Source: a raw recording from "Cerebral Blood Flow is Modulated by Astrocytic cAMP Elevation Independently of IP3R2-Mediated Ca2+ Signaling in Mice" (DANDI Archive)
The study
Astrocytes wrap the brain's blood vessels. The authors ask whether a rise in astrocyte cAMP changes vessel diameter, and whether that needs calcium release through IP3 receptor type 2. In test mice, astrocytes carry bPAC, a bacterial enzyme that makes cAMP under blue light.

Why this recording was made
It is one of many, and was not chosen for what it shows. This is a control for the bPAC mice: a 10-week-old female C57BL/6j under ketamine-xylazine, given a 1 s blue pulse. Somatosensory cortex is seen from above with a one-photon macroscope. A red calcium indicator in astrocytes brightens as calcium rises; vessels are dark and single cells are not resolved. Left: fluorescence, fixed contrast. Right: smoothed change from the first 14 s (mid-grey none, white brighter, black dimmer; -20% to +20%). The clip runs 0 to 89.4 s, 150 frames about 0.6 s apart, each averaging three raw frames; it is an excerpt of a longer recording. Blue light is on from 14.2 to 15.2 s; an even flash then is light leaking into the camera. Blood volume, movement and bleaching also alter brightness; motion and bleaching are uncorrected. Scale is not recorded; orientation may be rotated or mirrored.

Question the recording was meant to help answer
Without bPAC, does the blue pulse itself alter the astrocyte calcium signal or the vessels, and if so when and where?

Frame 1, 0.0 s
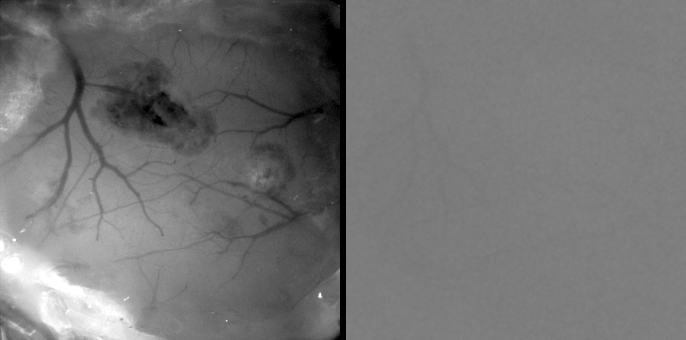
Astrocytes tile this cortex and press their endfeet against its vessels, and their pooled calcium indicator gives the diffuse glow between the branching surface vessels. The vessels are dark because they carry no indicator and haemoglobin absorbs light. Several trees enter from the edges and taper into fine branches; arteries and veins cannot be told apart securely here.

In other work, astrocyte calcium rises when noradrenaline or other transmitters act on Gq-coupled receptors and IP3 receptor type 2 releases calcium from the endoplasmic reticulum. Endfeet can then release agents that dilate or constrict vessels. Ketamine-xylazine is known to dampen such signals, so the astrocytes are probably quiet.

Without bPAC, the coming blue pulse should make no cAMP in these astrocytes. It therefore tests light alone, which is not assumed harmless: strong blue light has dilated vessels in unmodified mice, and heating is possible.

At present the astrocyte signal sits near its baseline, with an almost uniform change map and only a faint darkening along the large vessel tree, which could be slight movement or blood volume. The mottled dark patch is possibly old blood or altered tissue over the cortex, and the ringed bright spot perhaps an injection site; neither should be read as normal cortex.

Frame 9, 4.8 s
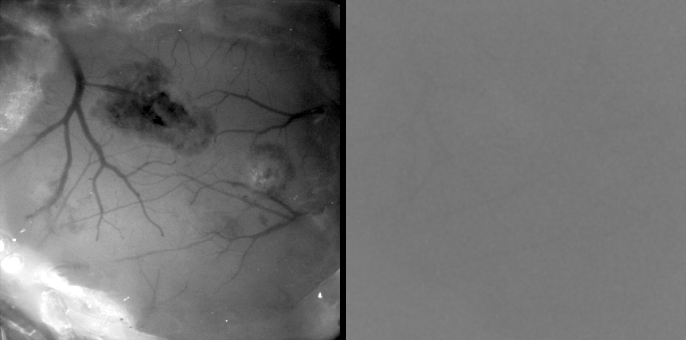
The astrocytes stay quiet: over these 5 s no patch of cortex brightens and no wave crosses it, which fits resting calcium under ketamine-xylazine. Events confined to single cells or endfeet could still be lost in this pooled signal.

The vessels keep their visible calibre. The faint darkening along the large tree noted earlier is not lasting: it weakens, thin shadows follow the finer oblique vessels near 2 s, little remains at 3.0 s, and the large tree shows again at 4.2 s. The tissue does not measurably shift sideways, so passing changes in the blood each vessel holds are likelier than movement. Slow vasomotion could return at about this interval, as could breathing or heartbeat, which are too fast to be followed at one frame per 0.6 s.

The whole field ends slightly darker than it began, by somewhat under 1%. Such even dimming fits bleaching, lamp drift or a little more blood better than falling astrocyte calcium. A response to the pulse will have to exceed this background.

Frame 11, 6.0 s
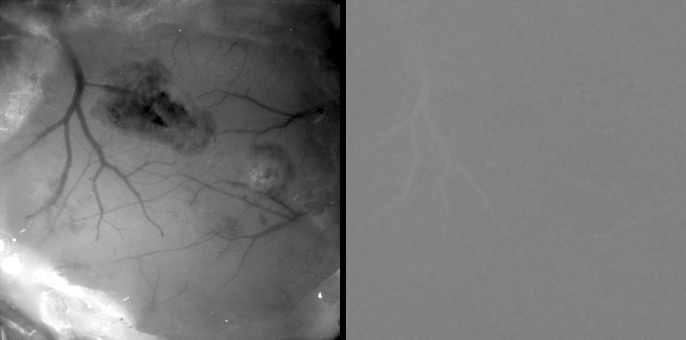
The vessels, rather than the astrocytes, probably account for the clearest change here. Between 5.4 and 6.0 s the large tree goes from almost invisible in the change map to slightly brighter than baseline along trunk and branches, the reverse of its earlier shadow, with fainter traces along vessels of the opposite trees.

The likeliest cause is a fall in blood content or absorption, letting more astrocyte fluorescence through. Sideways motion should pair bright and dark edges, which are not seen, but a small focus shift could look similar, and the whole field has changed as well. Endfoot calcium would be unlikely to rise along several trees within 0.6 s, and calibre does not visibly change.

The cortex between vessels also brightens, evenly and by about 1.6% since 4.8 s, the largest swing so far. This is too sudden and too uniform for a calcium wave, and steady bleaching cannot reverse, so a change of blood volume, focus or lamp output fits better. It precedes the blue pulse, so similar vessel brightening later would not by itself indicate a light effect.

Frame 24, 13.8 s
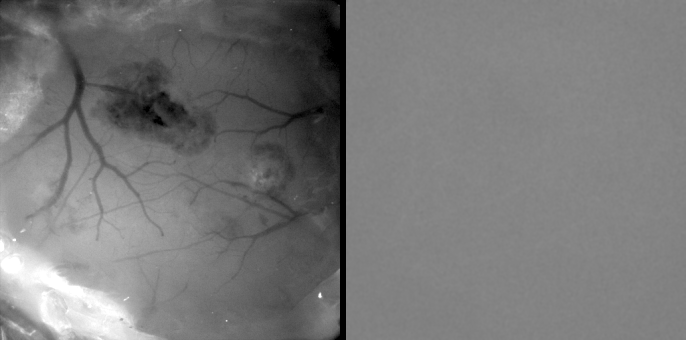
The astrocytes remain near resting calcium right up to the blue pulse. From 7.2 to 13.8 s no wave spreads, and the surroundings of the vessels do not separate from the cortex between them. By 13.8 s the field is about 0.7% above baseline, with a barely darker area in the mottled patch and the cortex beside it leading by some 0.3%. These differences are as small as earlier fluctuations, so they are not good evidence of a calcium change.

The vessel brightening at 6.0 s largely fades by 7.8 s, but the system does not return to where it was. The cortex stays more than 1% brighter than in the first 5 s, and the vessels stay about 3% less dark. The short-lived excess along the tree fits a passing change in blood content. The lasting step probably includes a small focus shift, because the ringed spot and window edge also lose a little contrast, although less blood could contribute.

The resting state therefore wanders by about 1% either side of its mean, and includes a lasting step with no blue light. Because the map is referenced to these same 14 s, changes after the pulse are best judged against the level just before it.

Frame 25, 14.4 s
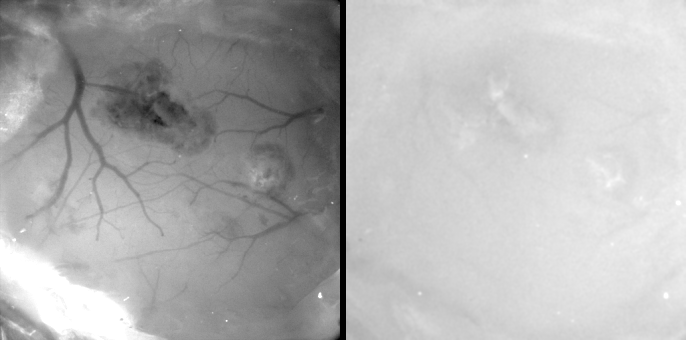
The blue pulse has begun, and the sudden brightening says little about the astrocytes: it is mostly blue light reaching the camera. From 13.8 to 14.4 s almost the whole field jumps by somewhat over a tenth, with no origin or spreading front. Astrocyte calcium released through IP3 receptors usually takes a second or more to build and would be unlikely to rise this evenly.

The pattern also follows tissue optics. The excess is strongest on small shiny specks, in the core of the mottled patch and on the ringed spot, where reflection or a low starting signal would exaggerate added light. Some vessels show faintly darker than the cortex beside them, probably because haemoglobin absorbs blue light; their visible calibre is unchanged.

A small calcium or vessel response could be hidden beneath this leak, so the test of light alone starts once the pulse ends.

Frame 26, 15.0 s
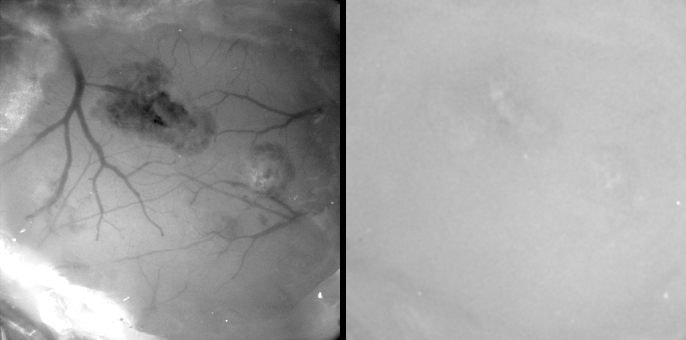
The blue light has not visibly driven a calcium wave in the astrocytes. Between 14.4 and 15.0 s the even brightening falls by nearly a third across the cortex, to about a tenth above baseline, and no patch rises against it. The pulse ends at 15.2 s, so this frame probably averages two lit exposures and one unlit. That would leave about two-thirds of the leak, almost exactly what is seen.

The extra glow on the shiny specks and the ringed spot shrinks to between half and two-thirds, roughly in step with the cortex, as leaked light should. A small share of photoactivation is still possible: in other work the red indicator R-GECO1 brightens under blue light without any calcium change, decaying within a second or so [PMC3586699]. A small calcium rise could also hide beneath the leak.

The vessels keep their visible calibre, and their faint shadows weaken as the blue contribution falls. Brightness remaining after the pulse will separate these explanations better.

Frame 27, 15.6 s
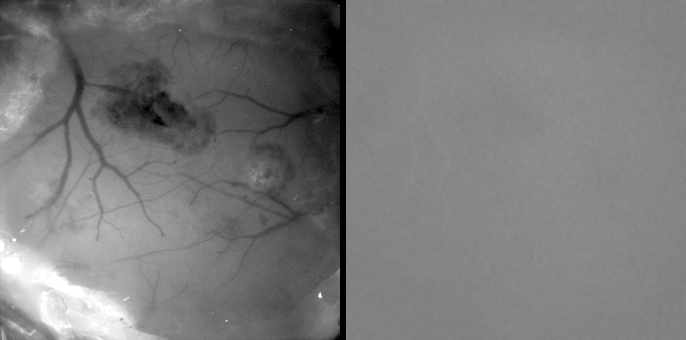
The astrocytes emerge from the pulse with pooled calcium close to rest. Once the blue light is off, the brightness across the cortex collapses within one frame, from about a tenth above baseline to roughly 1%, and the extra glow on the shiny specks and ringed spot goes with it. Calcium pumped back into stores would take seconds to fall this far, so nearly all of the brightening was leaked light.

The remainder is not even. Compared with the level just before the pulse, the cortex under the large tree is only about 0.2% brighter, but the cortex on the far side of the mottled patch, toward the ringed spot and the opposite vessels, is about 1% brighter, with the patch core itself lagging. This could be the start of a small regional calcium rise, slight photoactivation, or less blood absorbing light there; one frame cannot decide.

The vessels keep their visible calibre. Very faint brightening along the large tree resembles the flicker at 6.0 s, so it is not evidence of a light response. Slower calcium or vessel responses, taking seconds, remain possible.

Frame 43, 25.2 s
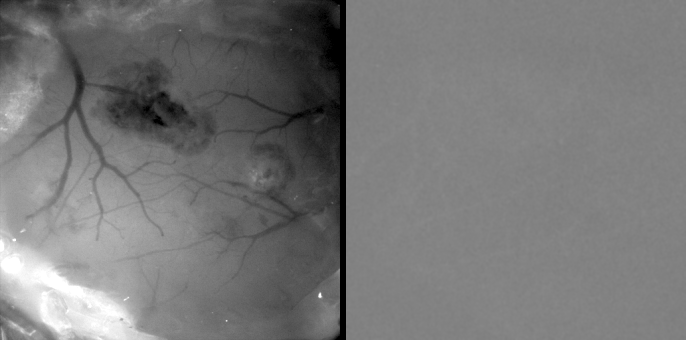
A patch of cortex brightens for several seconds after the light, a small regional rise that could be astrocyte calcium. The cortex bordering the mottled patch on the side of the ringed spot reaches about 1.5% above its pre-pulse level at 16.8 s, holds near that until about 22 s, and is back by 25.2 s. At 16.8 s a weaker rise covers nearly half the field, then it shrinks toward this focus. The cortex below the large tree is back at its earlier level by about 18.6 s, and no travelling front is seen.

A rise lasting several seconds fits calcium released in many astrocytes, but also a local fall in blood volume; haemodynamics can change widefield brightness of a calcium-independent fluorophore by about this much [PMC12119086]. Photoactivation should fade sooner and follow the blue light, which this pattern does not. No other control recording checked, including two from this mouse, shows it after the pulse, so it may be spontaneous. A bPAC mouse from the same deposit rises by about 20%.

The surface vessels keep their visible calibre, and their faint bright traces are weaker than the flicker at 6.0 s. Light has produced no clear dilation or constriction so far, though a few percent in diameter would be hard to see.

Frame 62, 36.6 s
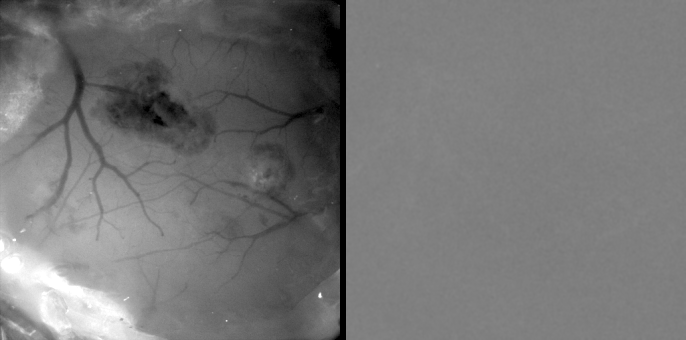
The regional rise beside the mottled patch has ended, and the astrocytes return to resting levels through 21 s after the light. From 25.2 to 36.6 s no patch of cortex rises and no wave spreads. The last of the earlier brightness is lost by 27 s; the cortex then stays within about 0.3% of baseline, rather below its level just before the pulse. This levelling fits the end of a transient better than steady bleaching alone, though a trend this small cannot settle it.

The surface vessels also keep their visible calibre. Thin bright traces along the large tree strengthen and weaken, clearest near 27.6 and 35.4 s, but do not vanish; they remain about half as strong as the flicker at 6.0 s or less. Dilation should instead add absorbing blood and darken the vessels, so these traces give no support for the light-induced dilation reported in other unmodified mice [PMC5290324]. Vessels lighten slowly against the cortex in other control recordings too, perhaps because the surrounding indicator bleaches while background light over the vessels does not. A constriction of a few percent still cannot be excluded.

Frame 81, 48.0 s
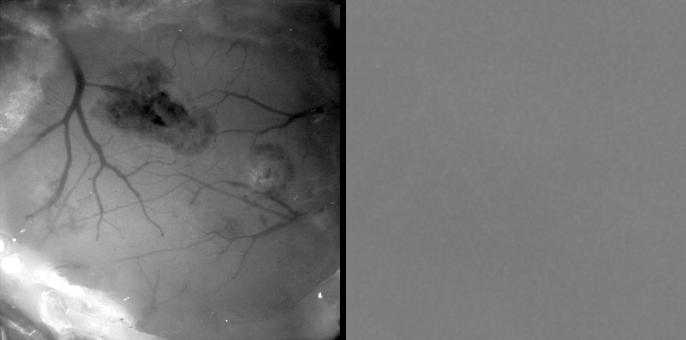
The astrocytes show no large calcium rise through 33 s after the light, but the cortex is not uniform. From about 41.4 to 43.2 s the tissue below the large tree's branches dips some 0.8% under baseline, while the cortex toward the opposite trees stands about 0.6% above it. The dip is gone by 44.4 s and a weaker contrast is present again at 48.0 s. Finer vessels inside the dim area darken with it, so a local increase in blood probably causes the dip; a small regional calcium difference cannot be excluded. No front moves between the two regions.

The large tree stands out faintly bright against this dimmed cortex near 42.6 s and less so by 44.4 s, while its visible calibre holds. Uneven blood content remains likelier than endfoot calcium or sustained constriction.

This period matters for the control. In other work, responses to cAMP made by bPAC outlast a brief flash by many seconds, halving in about 10 s [PMC8522238], so a slow effect in test mice could fall in this window. Light alone produces no comparable large, shared calcium rise here, although small or single-cell events could be missed. The regional contrast, arising more than 25 s after the light, also shows that differences of this size can occur without a pulse immediately before them.

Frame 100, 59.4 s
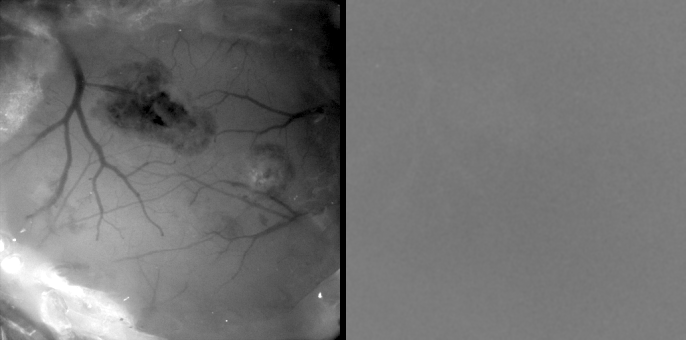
The astrocytes show no calcium rise through 44 s after the light; instead, their pooled signal sinks slightly. The cortex wavers between baseline and about 0.7% below it until 51.6 s, drops by nearly 1% within the next 2 s, and then stays about 1% below baseline from 54.0 to 59.4 s. The dimming is deepest, about 1.3%, in the open cortex below the large tree, and no front moves across the tissue.

Slow bleaching is a plausible part of it: other control recordings fall steadily, by roughly 2 to 5% over the same time. A step within 2 s is too quick for bleaching, however, so slightly more blood in unresolved small vessels probably adds to it, and a small shared fall in calcium cannot be excluded.

The mottled patch dims less than the cortex around it, so it stands out faintly. It probably holds little indicator, and fixed background light would mute any fractional change there, so this is not local astrocyte activation.

The large tree keeps its visible calibre, and its faint bright traces, clearest near 54.0 s, weaken slightly. They give no clear sign of a delayed vessel response to light.

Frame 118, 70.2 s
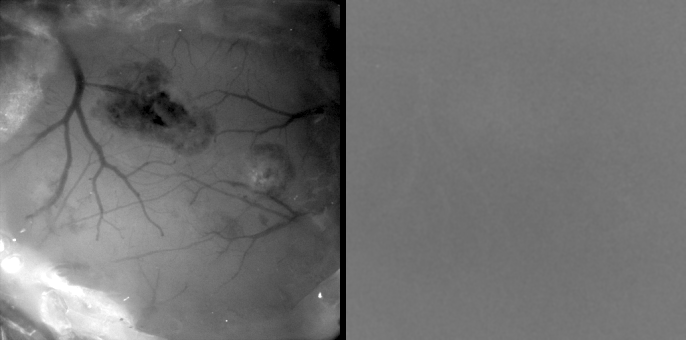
The astrocytes still show no calcium rise 55 s after the light: no patch of cortex brightens and no wave crosses it. Their pooled signal stays slightly below baseline and wavers, recovering a little around 61 and 66.6 s, then dipping to its lowest at 68.4 to 70.2 s, by roughly 1 to 2%. The open cortex among and below the large tree's branches dims a little more than the opposite margin and the mottled patch.

Bleaching may set the slow trend, but it cannot reverse or step down within 2 s, so small changes in blood volume or lamp output probably ride on it. A slight shared fall in calcium remains possible.

At 70.2 s the large tree's branches again stand out faintly bright, with their visible calibre unchanged. The vessels may simply dim less than the cortex beside them, so this does not indicate endfoot calcium or constriction. A late vessel response to light remains unsupported.

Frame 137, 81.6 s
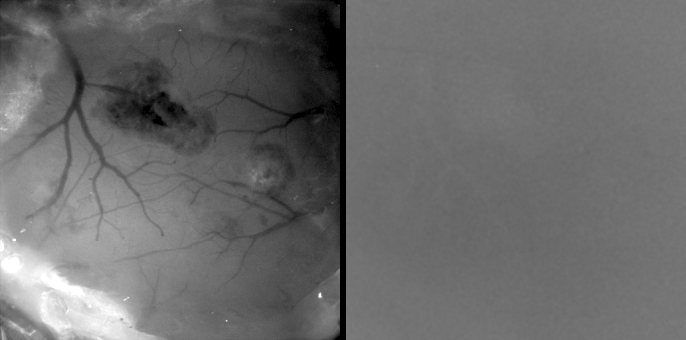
The astrocytes still show no calcium rise 66 s after the light; their pooled signal instead reaches its lowest level so far. It recovers slightly at 72.0 and 75.6 s, then sinks unsteadily from 78.0 to 81.6 s to 3% or slightly more below baseline in the open cortex among and below the large tree's branches. No dark front crosses the tissue.

The dimming is weaker over the mottled patch and toward the margins, about 2%, which a lamp change alone would not readily produce, although fixed background light could mute it there. Bleaching where excitation is strongest, with small blood-volume swings superimposed, fits better. A slight shared fall in calcium remains possible, but haemoglobin absorption cannot be separated from it here.

The large vessels keep their visible calibre. Their branches again look faintly bright at 81.6 s, as when the cortex dipped at 70.2 s, supporting the view that they simply dim less than their surroundings. This late, gradual drift has no clear tie to the pulse.

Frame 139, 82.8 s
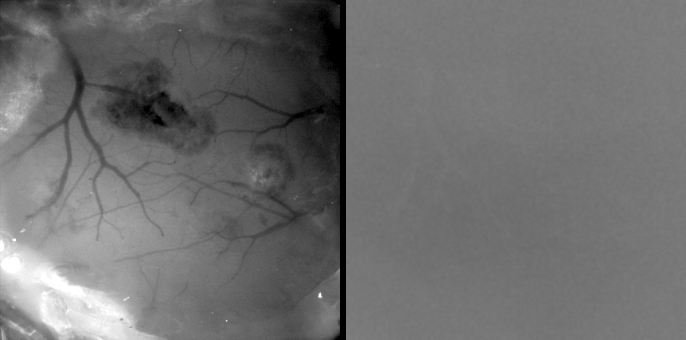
The astrocytes show no calcium event 68 s after the light. Their pooled signal only partly recovers from its late dip, regaining almost 1% in 1.2 s across the field. The open cortex below the large tree remains about 2.5% below baseline, while the cortex beyond the mottled patch is back to about 1% below. No patch leads and no front spreads, and the swing is about as small as earlier wavering.

Bleaching cannot reverse, so part of the dip at 81.6 s was something else, probably slightly more blood in small vessels or a lamp fluctuation. The mottled patch stands out slightly less as the cortex around it brightens, which fits a patch whose fractional changes are muted.

The large tree keeps its visible calibre, and its branches stay faintly bright. The cortex immediately around them is still well below baseline, so this remains consistent with vessels that simply dim less than their surroundings. Slight constriction cannot be excluded, but nothing ties it to the pulse.

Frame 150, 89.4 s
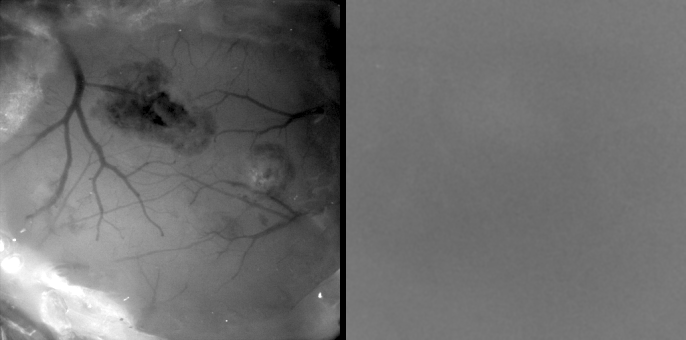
The astrocytes end the clip without a late calcium rise, 74 s after the light: no wave crosses the cortex, and small recoveries near 83 to 85 s do not last. Their pooled signal slips back to about 2% below baseline, nearer 3% in the open cortex below the large tree, and the mottled patch stands out again because it dims less. This repeats the late drift, for which bleaching plus small blood-volume swings remains the likeliest account.

The large tree keeps its visible calibre. Its faint bright traces strengthen near 88 s and weaken but persist at 89.4 s, which gives no support for a developing constriction.

For this control, the pulse's only clear direct effect was leaked light. A rise of about 1.5% beside the mottled patch followed from about 16 to 25 s, and whether it was calcium, blood or coincidence is unresolved. Without bPAC, light alone produced no large, shared calcium response and no obvious vessel change here. Single-endfoot events, diameter changes of a few percent and anything hidden during the pulse remain untested, and this is one anaesthetised mouse.

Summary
Astrocytes tile the cortex and wrap its vessels with endfeet. In other work, calcium released through IP3 receptors can let endfeet adjust vessel diameter, and anaesthesia strongly attenuates such signals [PMC9352348]. Here the pooled astrocyte signal wandered by about 1% either side of its mean before the pulse. At 5.4 to 6.0 s the large vessel tree brightened briefly, while the field stepped up by over 1% and the vessels stayed about 3% less dark than before, probably through changes in blood content and focus.

During the blue pulse the whole field jumped by about 13% at 14.4 s, then fell to roughly 1% above baseline by 15.6 s. Nearly all of this was leaked light. A small regional rise followed: cortex beside the mottled patch reached about 1.5% above its pre-pulse level at 16.8 s, held until about 22 s and was back by 25.2 s. It did not travel as a wave.

Near 42 s the cortex below the large tree dipped while the cortex toward the opposite trees stood above baseline. From about 53 s the field dimmed unsteadily, reaching about 3% below baseline in the open cortex at 81.6 s and about 2% overall at 89.4 s. Bleaching plus small blood-volume swings is the likeliest cause. The large vessels kept their visible calibre throughout.

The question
The movie answers this partly. Without bPAC, the pulse caused no large, shared astrocyte calcium rise and no obvious change in vessel calibre. A bPAC mouse from the same deposit, given the same pulse length, rose by about 20% at about 18 s, more than ten times the local rise here. The change at 14.4 to 15.0 s is leaked light, which could hide a small, fast response.

A small effect cannot be ruled out. The rise beside the mottled patch from 15.6 to about 25 s follows the pulse closely and could be regional astrocyte calcium or less blood absorbing light. It is absent after the pulse in the four other control recordings checked, two of them from this mouse, and regional contrasts of about 1% arose again near 42 s with no fresh pulse. It is therefore more probably spontaneous than a regular effect of light.

The late dimming has no clear tie to the pulse, but no unlit run is available. Averaged apparent vessel width changed by about 1% at most, no more than in other control recordings, but blur limits this measure. Single-endfoot events and diameter changes of a few percent could be missed, and this is one pulse in one anaesthetised mouse.

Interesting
1. The rise after the pulse is local and lasts several seconds. Photoactivation of the kind known for R-GECO1 halves in under a second [PMC3586699], and the pattern does not follow the leaked light. Regional calcium and a local fall in blood volume both fit. I am confident of the rise, unsure of its cause, and moderately inclined to think it spontaneous. Repeated lit and unlit runs, haemoglobin reflectance and a calcium-independent fluorophore would separate these.

2. The vessels change without blue light. The large tree and the finer vessels darkened in turn during the first 5 s, then brightened at 6.0 to 6.6 s, leaving a lasting step. Blood content changing with breathing, heartbeat or slow vasomotion could explain the flickers; a small focus shift may explain part of the step, since the ringed spot also lost contrast. Faster imaging with respiration and pulse recorded would tell.

3. The late dimming is uneven, deepest below the large tree, and partly reverses, so bleaching cannot be its only cause. Other control recordings dim more, by roughly 5 to 7% over the clip. The mottled patch dims less than its surroundings, perhaps because it is old blood or injured tissue holding little indicator. Confidence is moderate for muting there and low for injury. Histology for blood products, GFAP and indicator expression would help.

